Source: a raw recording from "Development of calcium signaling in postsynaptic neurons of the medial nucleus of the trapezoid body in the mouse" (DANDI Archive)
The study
The medial nucleus of the trapezoid body (MNTB) is an auditory brainstem relay of glycinergic neurons, each driven by a giant glutamatergic synapse, the calyx of Held. The authors image calcium in slices from mice aged one day to three weeks, spanning hearing onset (about day 12), while giving transmitter receptor agonists or trains of electrical stimuli, to ask how calcium signalling through these receptors changes with age.

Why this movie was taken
It is one of many recordings, here AMPA (agonist of AMPA-type glutamate receptors) on a slice from a female mouse at postnatal day 14. Widefield GCaMP fluorescence, brighter when calcium rises; the GCaMP version and which cells express it are not stated. Left: raw fluorescence, fixed contrast, not bleach-corrected. Right: dF/F against the first 40 s, roughly bleach-corrected, black -4.8%, dark grey none, white +14.4%. Motion is uncorrected: paired light and dark edges suggest movement, slowly darkening cells may be bleaching, and bands or uniform shifts may be optical. 100 frames, about 6 s apart (every second raw frame), 0 to 595.1 s; 4x4 binning. Drug times, dose and spatial scale are not recorded; orientation may be rotated or mirrored.

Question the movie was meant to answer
Does fluorescence in the MNTB change during a recording with AMPA at this age, and if so when, where and by how much?

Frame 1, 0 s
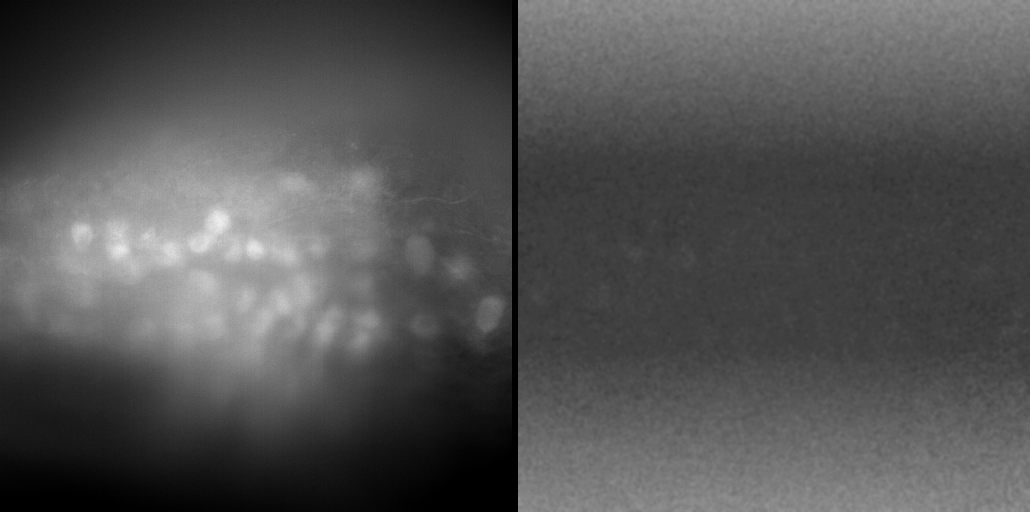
The MNTB converts excitation into precisely timed inhibition: each round principal neuron is driven at its soma by a calyx of Held, whose glutamate opens AMPA receptors, and the neuron then releases glycine onto other auditory brainstem nuclei. In this slice, rounded GCaMP-bright cell bodies, probably principal neurons, lie crowded in a band over a haze from out-of-focus cells and neuropil, with a few more isolated somata at one end and thin fibres, probably axons, running near them.

Bath AMPA bypasses the calyx and acts on receptors directly. Calcium could enter through AMPA receptors lacking GluA2, or through voltage-gated channels once the cell depolarizes; GCaMP cannot separate these routes. The first is a serious candidate here: other work finds almost no GluA2 at this synapse before hearing onset and calcium-permeable receptors throughout development, as slow GluA1 gives way to fast GluA4 (PMC6961283).

For now the nucleus appears to be at rest. The dF/F is close to zero across the cell band, with only faint traces at a few somata, and the lighter bands outside it follow no cells and are probably optical. Raw brightness differs among somata, but that may reflect expression or focal depth as much as resting calcium.

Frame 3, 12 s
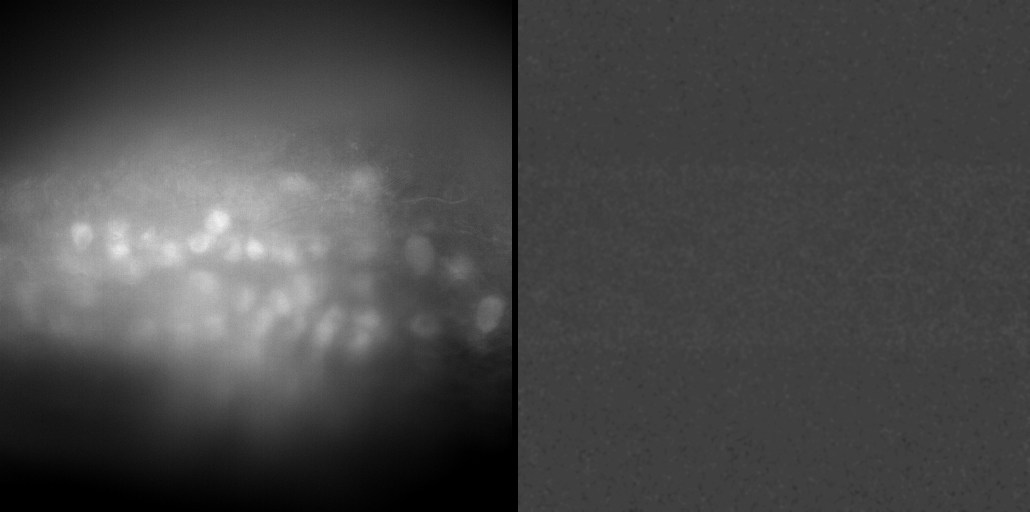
The MNTB neurons stay at resting calcium: no soma, fibre or patch of neuropil rises above the noise in dF/F, and the same cell bodies keep their raw brightness and positions. The faint somatic traces of the first frame have faded too, so they were probably slight movement or early bleaching and not calcium signals.

The lighter bands outside the cell band disappeared together between 6 and 12 s, on both sides and across the full width of the field. No cellular calcium signal would follow that geometry, which supports an optical origin, and it means signal in the dim margins should not be read as neuropil activity.

At this sampling, brief spikes could be missed, but no sustained spontaneous calcium rise is seen. These frames belong to the reference period, so near-zero dF/F is partly built in; the steady raw somata are the better evidence that AMPA has not yet had a visible effect.

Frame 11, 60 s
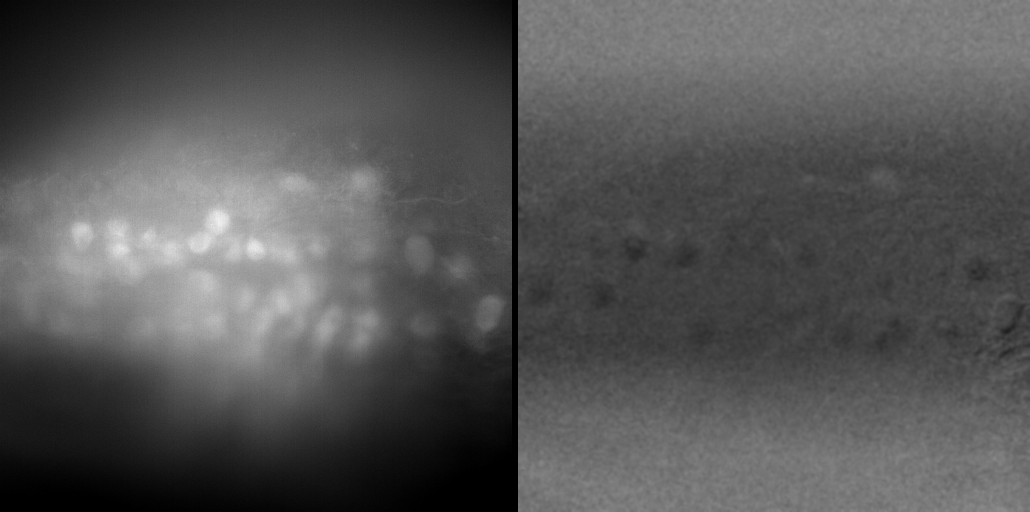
The MNTB neurons still show no shared calcium rise. Instead, from about 42 s a scattered subset of somata loses about 1% of its fluorescence and holds that loss through 60 s, while the raw cell bodies look almost unchanged. AMPA would be expected to raise calcium, so these losses are more likely bleaching or a slight shift in position or focus than a fall in calcium. Movement is the better-supported cause: the tissue has begun to creep, most at the sparse end, where light and dark edges appear together around the isolated soma and its surroundings, and one darkening soma has a lighter rim on one side. The creep is only a few percent of a soma's width, perhaps from a change in perfusion; early swelling is possible but untested.

One blurred soma at the edge of the cell band gains gradually, from about 0.5% at 42 s to nearly 2% at 60 s. It could be an early calcium response, but defocus could do the same.

The dim margins brighten together between 54 and 60 s, again following no cells, so this is probably optical and does not mark AMPA's arrival.

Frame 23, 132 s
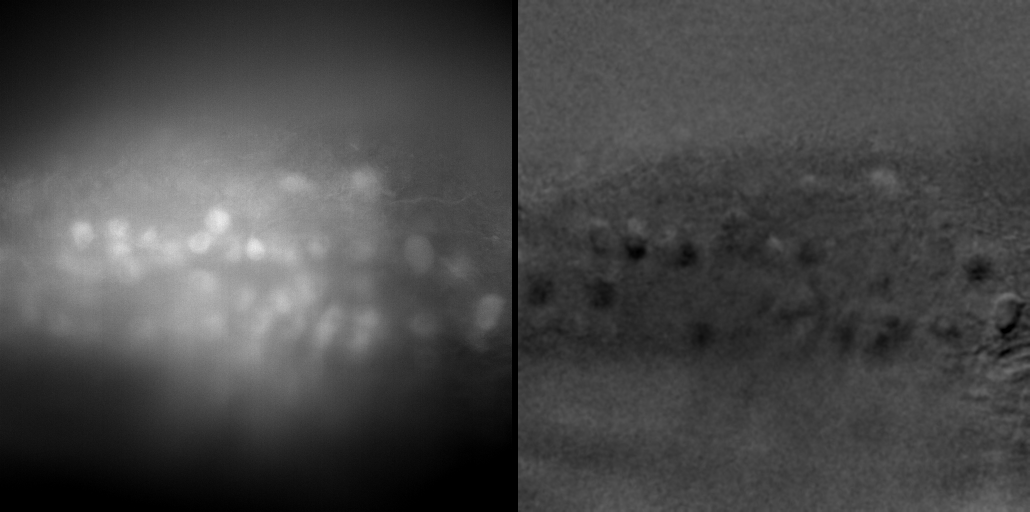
The MNTB neurons still show no shared calcium rise, so any AMPA present has not produced a visible excitatory response. The same scattered somata keep losing fluorescence, gradually and without a sharp onset, the darkest reaching about -3 to -4% by 132 s. The surrounding band changes much less.

Movement now seems too simple as the only explanation. Several dips are round and soma-sized with no matching bright edge, which fits cell-specific bleaching, defocus or a slow fall in resting calcium. The brightest somata are not the ones that darken most, so bleaching in proportion to brightness is not enough either. Drift still contributes: a light patch strengthens beside one darkening soma, and paired edges spread around the isolated soma at the sparse end.

The blurred soma at the band's edge stays near +2%, which makes it a weak candidate for a progressive AMPA response. The margins dim together between 120 and 132 s, again probably optically.

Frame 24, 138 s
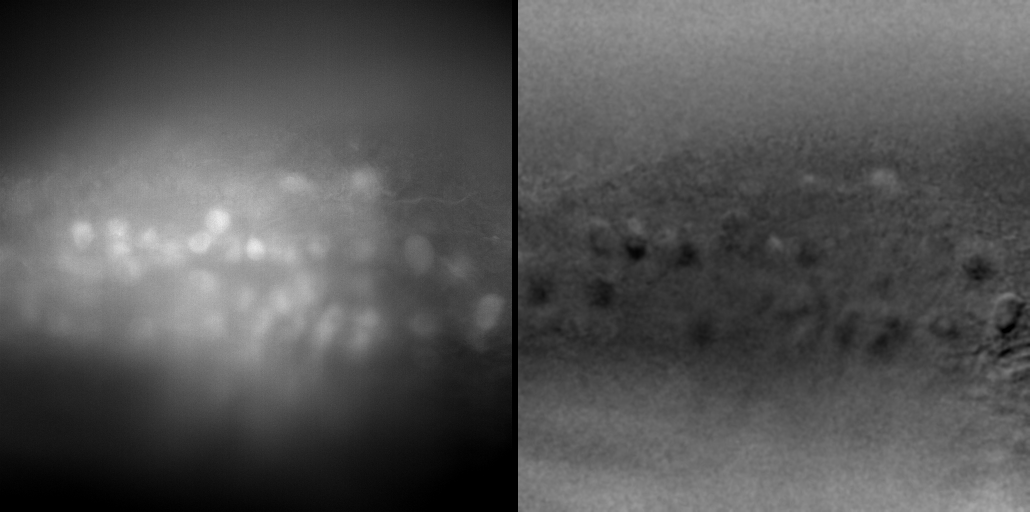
The MNTB neurons did not visibly change over these 6 s. The darkened somata keep their places and depth, at about -3 to -4% for the darkest, the blurred soma at the band's edge holds near +2%, and no new cell body or fibre lights up. There is still no sign of AMPA-driven calcium entry, whether because the drug has not arrived or because these neurons are not raising calcium enough to see.

The large change lies outside the cells: both dim margins brighten at once, by roughly 3-5% at the far edges, grading smoothly to almost nothing in the cell band. The gain mirrors across the middle of the image, spares the central rows and scales with local brightness. An even veil of stray light would add light to the band too, and neuropil activity should be strongest around the neurons and their inputs. A row-dependent change in exposure or illumination fits best, so this is not a drug response.

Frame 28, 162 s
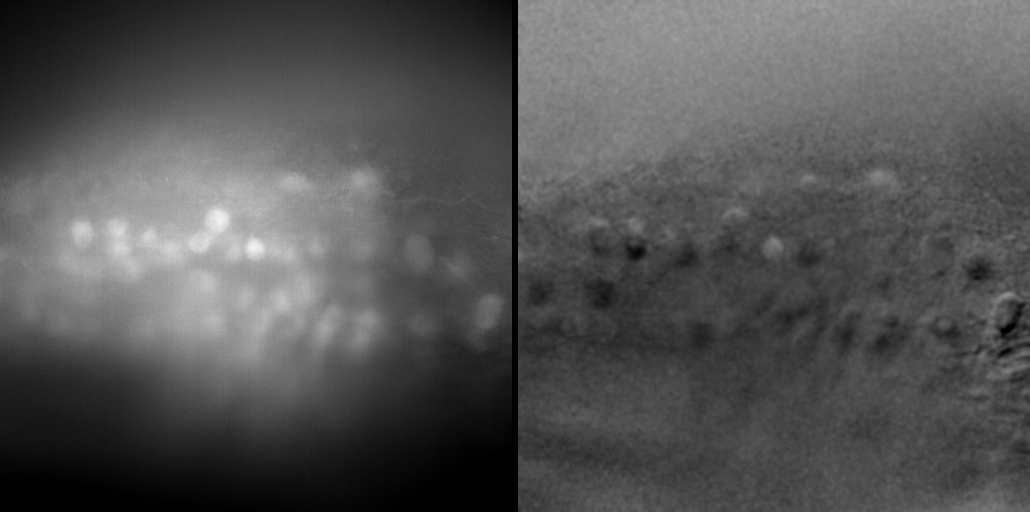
Calcium may be starting to rise, first in tissue beside the MNTB and then in two of its neurons, the best candidates so far for a response to AMPA. At 156 s the tissue outside one edge of the band brightens by about 2.5% while the opposite margin does not, so the usual two-sided optical change cannot explain it. Out-of-focus cells or processes there may be responding, although no single source is resolved.

Between 156 and 162 s, one of the brightest, compact somata goes from a faint light patch on one side to a nearly whole-soma gain of roughly 3%. In the same step another bright soma, a few cell widths away, gains a smaller light cap. Depolarization opening voltage-gated calcium channels, or entry through AMPA receptors, could do this. If AMPA is arriving, it may be reaching that side of the slice first.

Drift fits less well, since adjacent somata keep their light and dark edges, but a single frame cannot show that either rise will last. Most darkened somata and the blurred edge soma change little. Both margins dim at 162 s, the symmetric optical change again, but the responding side keeps its extra brightness.

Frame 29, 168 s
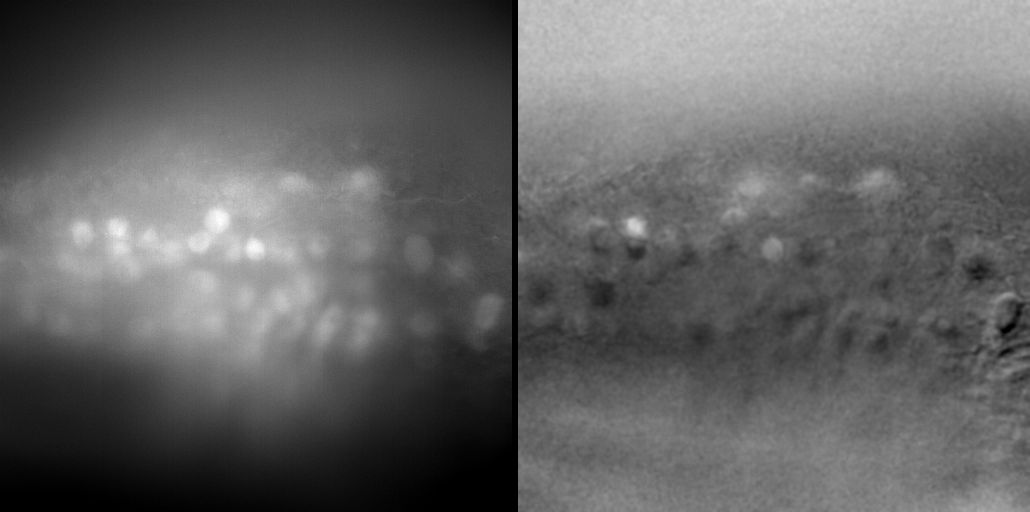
One MNTB neuron now raises its calcium strongly, the clearest cellular response so far. In a single 6 s step its whole soma goes from about +3% to roughly +10%, more at its centre, and it is visibly brighter in the raw image. Its outline stays put and the darkened neighbour shows no matching loss, so drift cannot explain it. I had attributed the light patch beside that neighbour to drift, but it lies on this soma and may have included an early calcium rise.

Other cells join in the same step. The compact soma climbs to about +5%, the capped soma to about +4%, and a blurred patch a few cell widths away from about +2 to +6%, probably one or more deeper neurons. The band as a whole lifts by about 1%, darkened somata included, probably mostly through haze from responding cells.

This fits AMPA reaching the slice and depolarizing cells past the threshold for calcium entry. In four other agonist recordings of this dataset, three with AMPA and one with NMDA, fluorescence starts rising at about 150-162 s, so a scheduled application is likelier than spontaneous activity. The margins' shared brightening is optical, but the extra few percent on the responding side persists.

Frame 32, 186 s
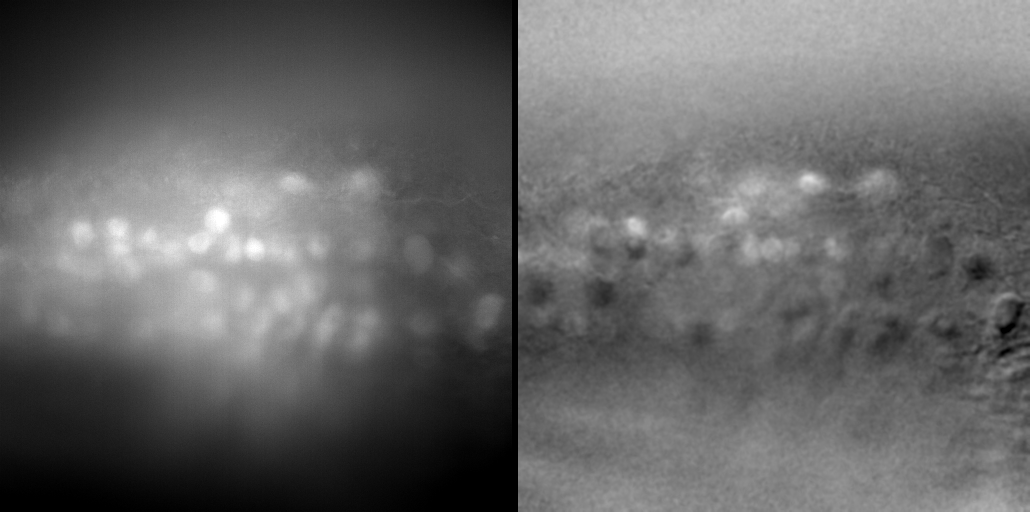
AMPA-like excitation now appears to be recruiting MNTB neurons one after another. A soma at the band's edge climbs over three successive frames from about +5% to roughly +10%, and the capped soma gains steadily to about +8%. The compact soma that rose at 162 s keeps climbing, to about +7%; a neighbour on one side joins by 180 s, one on the other side more weakly by 186 s, and another soma farther along the row lightens too. These gains build up in place without matching losses, so calcium entry explains them better than drift.

The first strong responder has already slipped a little from its peak. Calcium extrusion, receptor desensitization or calcium-channel inactivation could each cause that.

The staggered onsets fit a drug concentration rising through the tissue, with cells differing in depth or threshold. Spread through local circuits is not excluded. The haze rises as well, doubling the band's average gain to nearly 3%, so deeper neurons or neuropil are responding more widely than the sharp somata suggest. The darkened somata in the row lift only about as much as this haze, and those at the sparse end show no rise.

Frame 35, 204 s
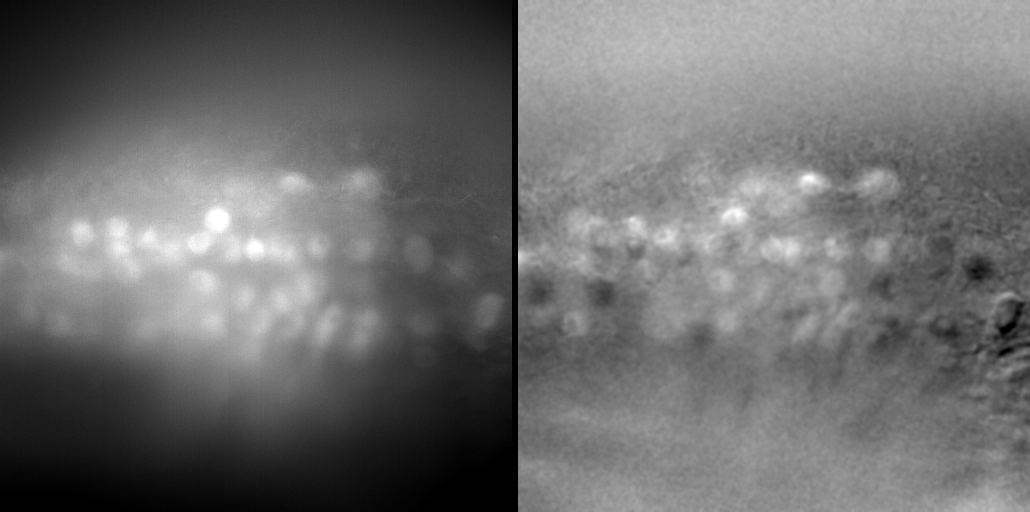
AMPA-like excitation is now reaching much of the MNTB. Somata across the later half of the cell band, which had risen by only a percent or two with the haze, lighten faintly from 192 s and clearly by 204 s, and the band's average gain reaches nearly 5%. The earliest responders lay toward one edge, next to the tissue that brightened first, and half-maximal gain arrives some 20-40 s later on the far side. This gradual sweep fits agonist concentration rising from one side better than isolated spontaneous activity, although it does not prove drug arrival.

Individual neurons still follow their own time courses. The capped soma climbs to roughly +11%, and the band-edge soma to about +12%. The first strong responder holds at about +10-11% but stands out less as the haze rises around it. One neighbour of the compact soma also levels off and blends into its surroundings while the neighbour on its other side brightens. Differences in calcium extrusion or channel inactivation could explain this. A newly strong soma lights as a ring, consistent with cytoplasmic GCaMP around a nucleus. The darkened soma beside the first responder has regained its loss, partly through haze; the dark soma at the sparse end shows no rise.

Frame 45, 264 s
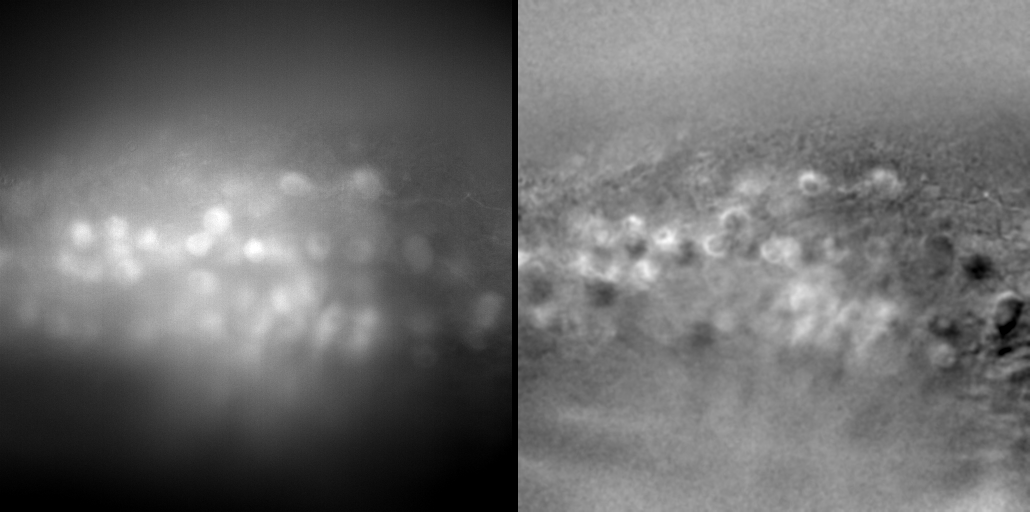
The calcium response is moving through the MNTB, not rising everywhere at once. A cluster in the later-recruited half lights from 216 s, joins into a patch of roughly +7-11% by 234 s and weakens slightly by 264 s. Activity also reaches somata nearer the sparse end, including an isolated one that peaks near +5%. This sequence supports agonist spreading through the slice, with depth or threshold setting each cell's onset. The band's average gain levels off near 6% from 228 to 258 s.

The strongest rises come late: two small somata beside the first responder reach about +13% at 228-240 s. The darkened soma between them peaks near +6% and falls back, though overlapping haze contributes. Neurons recruited earlier diverge. The capped soma loses its cap and much of its raw brightness, and others hold their gain. Extrusion or inactivation of calcium entry could end a rise while AMPA remains.

Several somata now show a light rim around a darker centre. I earlier read one such ring as cytoplasmic GCaMP around a nucleus, but swelling from sodium, chloride and water entry, or defocus, could also produce it, so rim brightness may overstate calcium.

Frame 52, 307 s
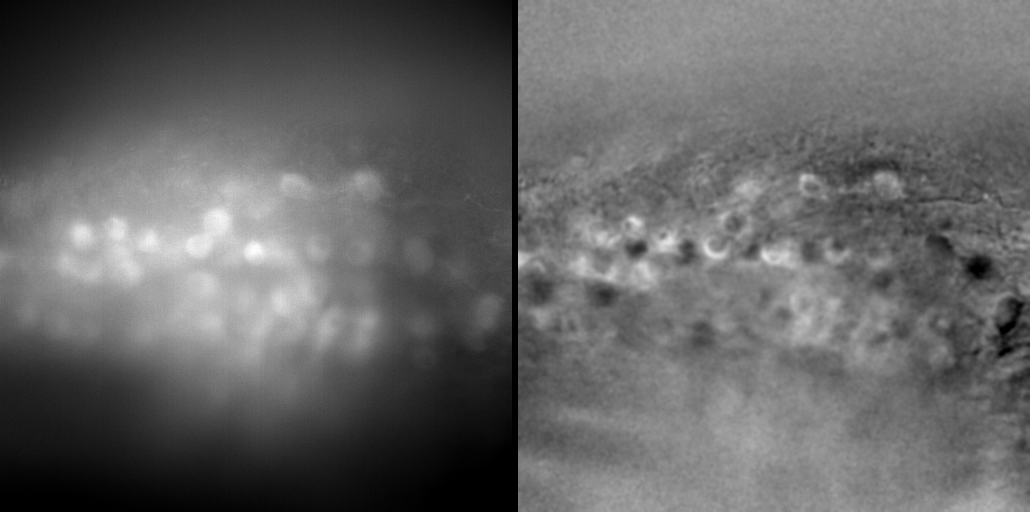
The MNTB calcium response is past its peak. The later-recruited cluster falls gradually from roughly +7-11% to about +4-7%, breaking up into pale rings and dark centres, and the haze sinks too: the band's average gain drops from about 6% to 4%. Main-row somata nearer the sparse end lose between a quarter and a half of the gain they had at 264 s. Calcium extrusion with less entry, through channel inactivation or receptor desensitization, could explain this, as could AMPA washing out; without drug times these cannot be separated.

Somata along the main row do not fade uniformly. The compact early responder loses about a quarter of its gain, while others keep bright crescents as their centres darken, especially from 289 s. Several crescents lie on the same side, and two somata at the upper edge of the band shift slightly in that direction, one leaving a dark cap behind it. The whole tissue reversed its earlier creep in this interval and now moves that way. Tissue movement, perhaps with swelling, therefore contributes, so these lasting rims are weaker evidence of sustained calcium than I suggested earlier. The dark gaps between somata may be moving or defocused cells rather than inhibited neurons.

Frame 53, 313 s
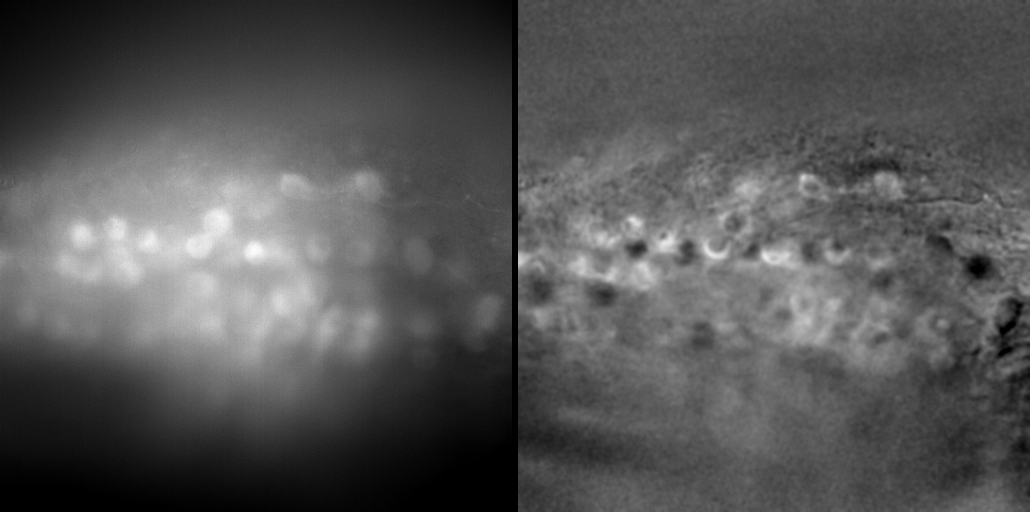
The MNTB neurons did not visibly change over these 6 s. The somata along the main row keep their bright crescents and dark centres in the same places, the later-recruited cluster stays raised at about +4-7%, and no cell lights up or drops out. Whatever is ending the response, whether calcium extrusion, inactivation of entry or AMPA washout, is therefore acting slowly, over tens of seconds. The unchanging crescents are equally compatible with sustained calcium in part of the cell image and with a lasting shift or swelling of the somata, so this step does not separate those readings.

The large change is again outside the cells: both dim margins fall together by roughly 4-5%, fading to nothing in the cell band. Neuropil losing calcium would not spare the region richest in neurons and inputs. The fall mirrors across the middle of the image and scales with local brightness, so it is very probably a change in exposure or illumination of the outer rows and not the end of the AMPA response.

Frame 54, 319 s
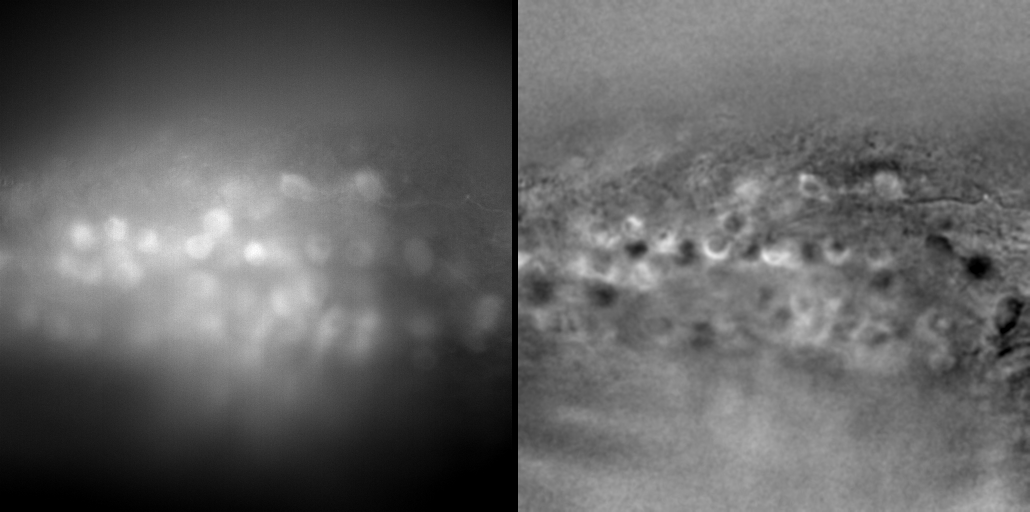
The MNTB neurons did not visibly change over these 6 s. The main-row somata keep the same crescents, and the dark centres and gaps stay put, while the later-recruited cluster remains slightly raised as pale rings. No soma or fibre newly lights or drops out, so the slow decline of the response shows no sudden end, and no second wave of calcium entry has begun. The fixed crescents still do not tell lasting calcium from a lasting shift or swelling of the cells.

Both dim margins brighten again by several percent, undoing the drop at 313 s, while the neuron-rich band barely changes. Such a quick reversal on both sides of the nucleus, without any somatic response, strengthens the case for flickering exposure of the outer rows. Calcium in MNTB neuropil would be expected to change among the somata and their inputs too, so neither the fall nor this recovery says anything about AMPA arriving or washing out.

